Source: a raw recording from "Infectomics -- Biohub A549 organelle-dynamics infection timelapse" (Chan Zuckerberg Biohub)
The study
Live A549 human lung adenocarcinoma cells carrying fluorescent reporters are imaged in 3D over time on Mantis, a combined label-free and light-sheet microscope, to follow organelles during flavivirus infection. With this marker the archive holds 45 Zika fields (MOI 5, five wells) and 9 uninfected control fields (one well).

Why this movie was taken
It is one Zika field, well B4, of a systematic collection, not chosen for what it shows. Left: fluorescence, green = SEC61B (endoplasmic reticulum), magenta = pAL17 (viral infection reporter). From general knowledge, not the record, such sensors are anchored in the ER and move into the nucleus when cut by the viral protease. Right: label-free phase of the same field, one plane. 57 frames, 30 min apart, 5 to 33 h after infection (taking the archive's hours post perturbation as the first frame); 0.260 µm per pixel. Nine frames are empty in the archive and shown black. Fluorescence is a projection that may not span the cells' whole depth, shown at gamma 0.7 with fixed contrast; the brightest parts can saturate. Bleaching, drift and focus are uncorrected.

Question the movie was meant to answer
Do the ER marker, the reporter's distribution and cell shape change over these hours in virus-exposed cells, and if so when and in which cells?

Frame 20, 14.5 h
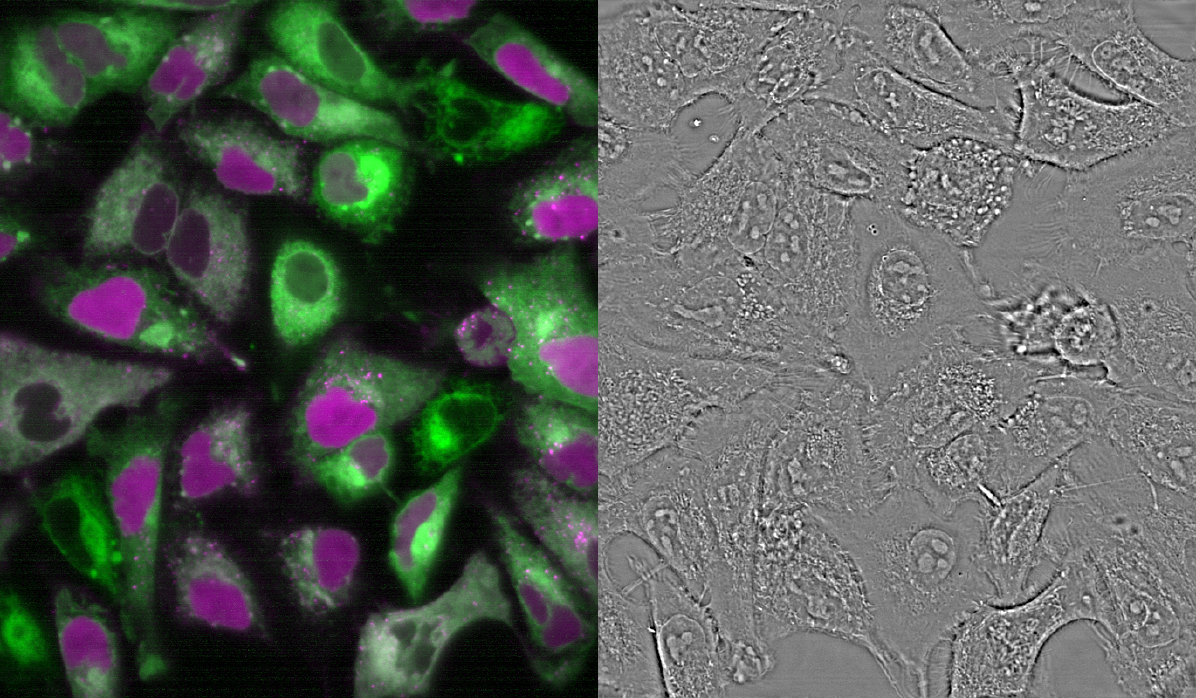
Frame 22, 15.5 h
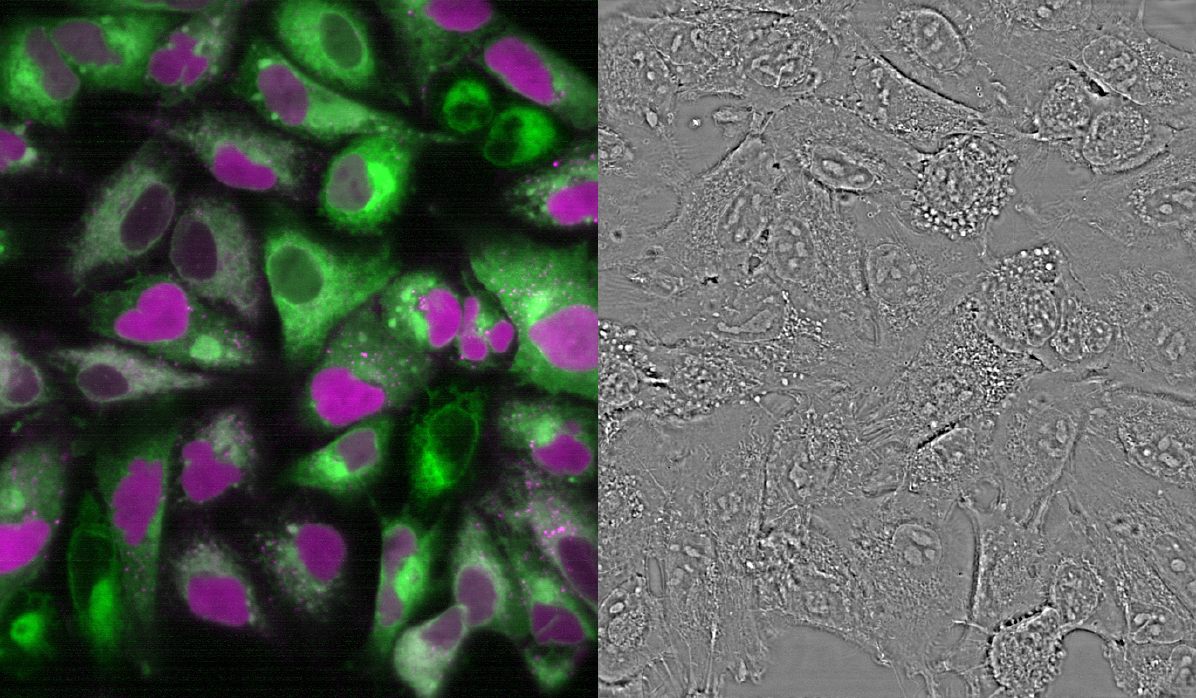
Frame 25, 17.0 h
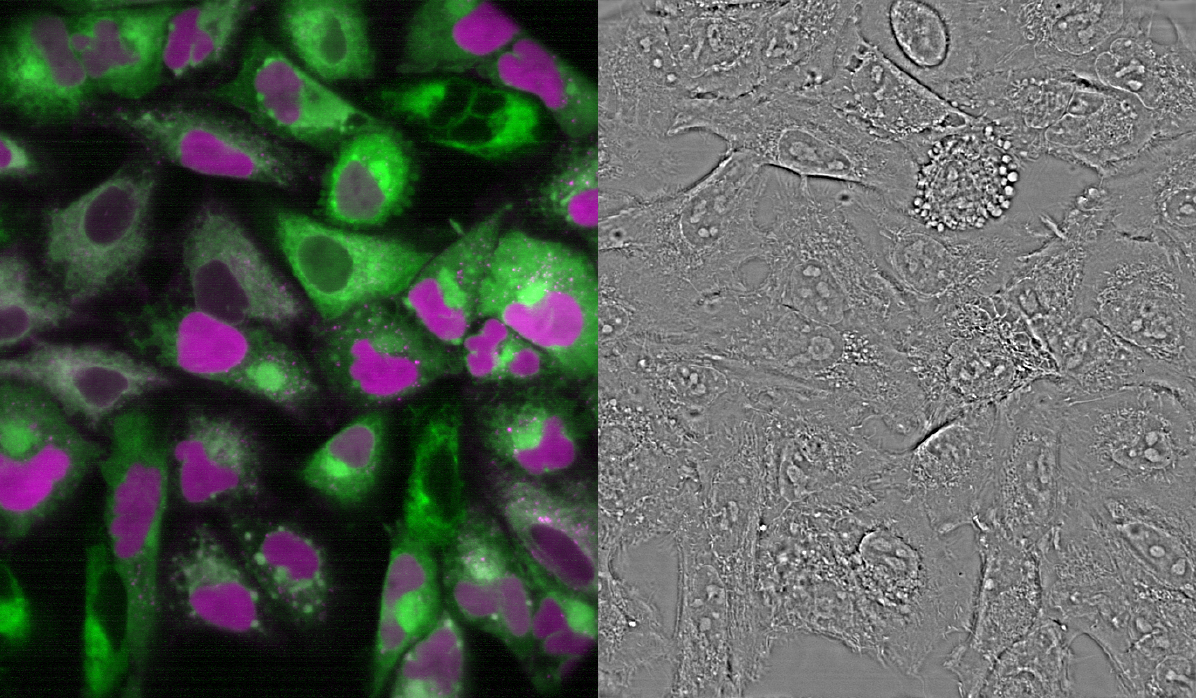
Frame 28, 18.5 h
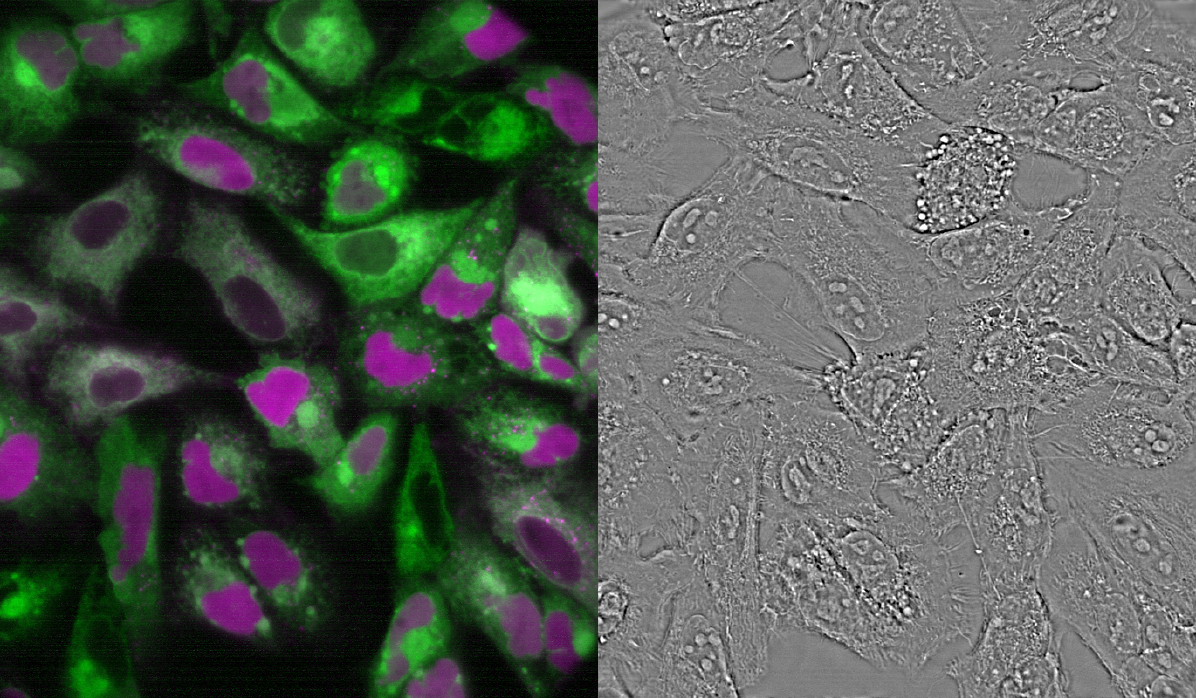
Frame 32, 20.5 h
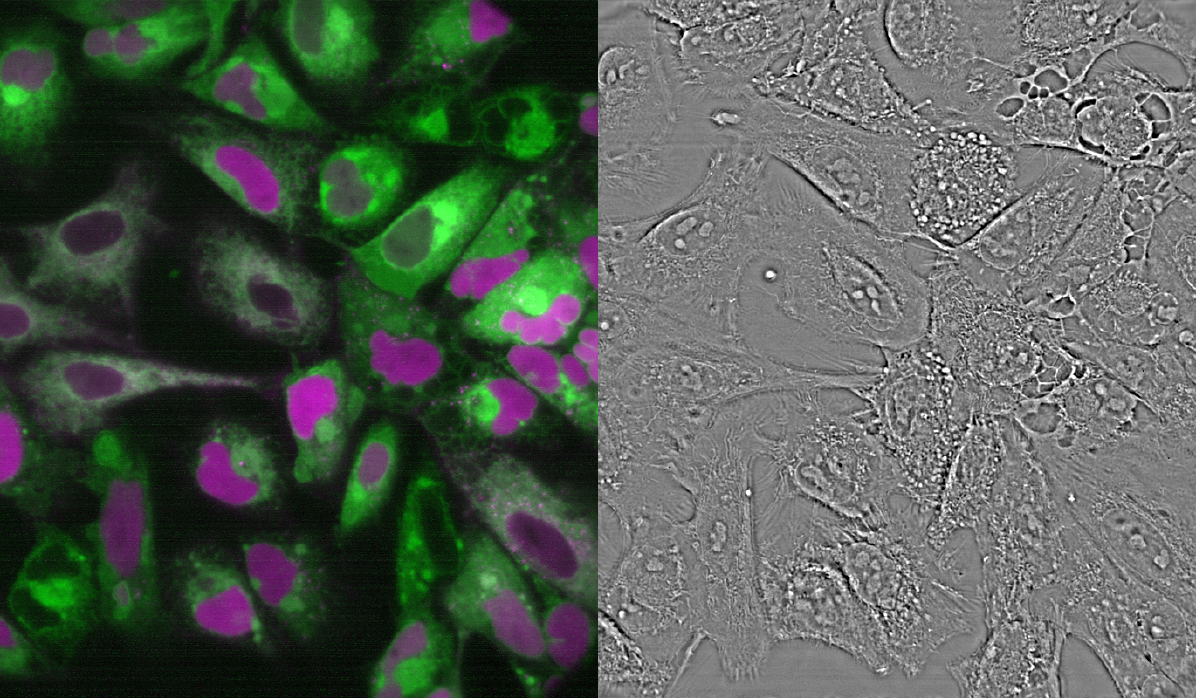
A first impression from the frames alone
Mother and probable daughter both lose nuclear pAL17 and rebuild lobed nuclei, about 16 h apart. Seen: the mother floods pAL17 at 14.0 h and divides by 15.0 h, and its right daughter has several pAL17-filled nuclear pieces. Following position frame to frame, that daughter seems to be the right-edge cell whose nucleus becomes a smooth oval by about 24 to 25 h, then releases pAL17 at 30.5 h and refills lobes around a SEC61B mass by 32.0 h. Inference: if the link is right, lobing can resolve and then recur in one lineage. A reporter-shifted cell may therefore re-enter mitosis, or its envelope may be prone to rupture. The image edge makes identity tentative and hides any sister.

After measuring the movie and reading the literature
Infected daughter cell's nucleus leaks, then refills
In one Zika-exposed lineage, a cell divided into a daughter with a nucleus in two pieces, and about 15 hours later that one daughter blebbed, spilled its nuclear reporter into the cytoplasm for one frame and took it back with no division seen, which looks more like a nuclear envelope rupture and repair than a second mitosis.

First, the limits. The second event is one leak in one cell, half outside the image. The decisive tests, a DNA or lamin marker and faster imaging, cannot be run here, and uninfected controls cannot show it because their nuclei hold no pAL17.

The first reader proposed that a lineage twice lost nuclear pAL17 and twice rebuilt lobed nuclei. It lost it twice, but apparently for different reasons, and the smoothing between is not shown.

The mother is a clear mitosis. At 14.0 h pAL17 fills the flat cell round a chromosome-shaped shadow; at 14.5 h it is rounded; at 15.0 h there are two daughters. The right daughter has an elongated or lobed nuclear piece and a small one. Cells carrying cleaved reporter can therefore divide; I saw three.

I followed this daughter by eye in every frame to the end; no gap was seen. The 'smooth oval' is only its left piece. The second stays behind a thin ER line until the image edge hides it.

From 29.5 h the cell blebs, its nucleus squeezed but full. At 30.5 h pAL17 is in cytoplasm and blebs: p99 falls from 0.61 to 0.29, then returns to 0.59 in thirty minutes. Summed visible signal barely changes, 930 to 877, and neighbours stay full. So it moved; projection, focus, bleaching and display do not explain it.

I favour nuclear envelope rupture and repair, at about 72%. Blebbing comes first, no rounding is seen, and there is no chromosome shadow. The leak lasts one frame, against two, three and three in true mitoses. In the last frame there is one cell, two pieces and no sister. Against this, ER covers much of the nuclear area in frames 52-53 and phase shows no clear nuclear outline, which a collapsed nucleus or a mitotic breakdown could both give. Contraction as the cause is inferred from order alone.

No repeat appeared among 10 of 70 flags viewed in two other Zika movies, and the screen missed one mitosis. Neither a rate nor absence is established.

The record has no paper. The nearest known result is PMC5527285: reporter efflux and return without mitosis under excess contractility. Zika-linked mitotic errors (PMC5180086) and pore damage by flavivirus protease (PMC7354628) are also in print. What is left is one probable case of a known process in a Zika-exposed cell; the virus's role is untested.

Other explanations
1. Second mitosis, sister outside the image: about 9%. For: time since last division fits, right side hidden, SEC61B over the nuclear area. Against: no rounding, no chromosome shadow, blebbing first, 1-frame leak, no sister in frame 57. 
2. Mitosis without cytokinesis: about 7%. Explains one cell with several pieces; but it had two pieces already, and there is no shadow. 
3. Failing cell death with transient permeability: about 9%. For: other cells bleb and lose pAL17 as they die, and this cell blebs again in frame 57. Against: it respread in 30 min and refilled (p99 0.85 in frame 57, partly because more of the cell is in view). It overlaps my reading, since death-type blebbing may be the trigger. 
4. Wrong cell: about 1%; no gap seen. 
5. Import or pore defect from viral protease alone: about 2%; re-import starts within 30 min.

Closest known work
Nearest: PMC5527285 (opened, passages). HeLa cells with unrestrained contractility; an NLS reporter suddenly leaves the nucleus without mitotic entry and returns; 56 events in 292 cells over 4 h, mean 15 min, none in 83 controls. Same: efflux, no division, fast return, contraction link. Differs: no virus, phosphatase knockdown. Left as new: one such event in a Zika-exposed A549 cell, in a daughter with a fragmented nucleus. 
PMC8657813 (abstract only): interphase ruptures from cytoskeletal compression and ESCRT repair; no virus. 
PMC5180086 (opened, passages): Zika-infected neural progenitors with H2B show multipolar mitoses, laggards and micronuclei, close to the first event; no rupture. 
PMC7354628 (opened, passages): Zika and dengue protease damages nucleoporins, nuclear envelope distended; fixed cells, no leak-and-repair. 
PMC9640912 (opened, passages): ER-anchored NLS reporter cut by flavivirus protease, live; same principle (not shown to be pAL17); no leaks in the passages read.

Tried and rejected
Automatic overlap tracking failed because touching nuclei merged. A screen for nuclear loss flagged 18, 39 and 31 cases in three Zika movies and 4 and 9 in controls; it found this event and the mother's mitosis, but missed the neighbour's mitosis (not among its flags), so it is not fully sensitive. Fifteen further flags viewed: moving, dying or truly dividing cells. This gives no rate. Nuclear width before the leak was dropped as a compression measure because the outline touches the edge in every frame. Lobing resolving to a single oval was rejected.

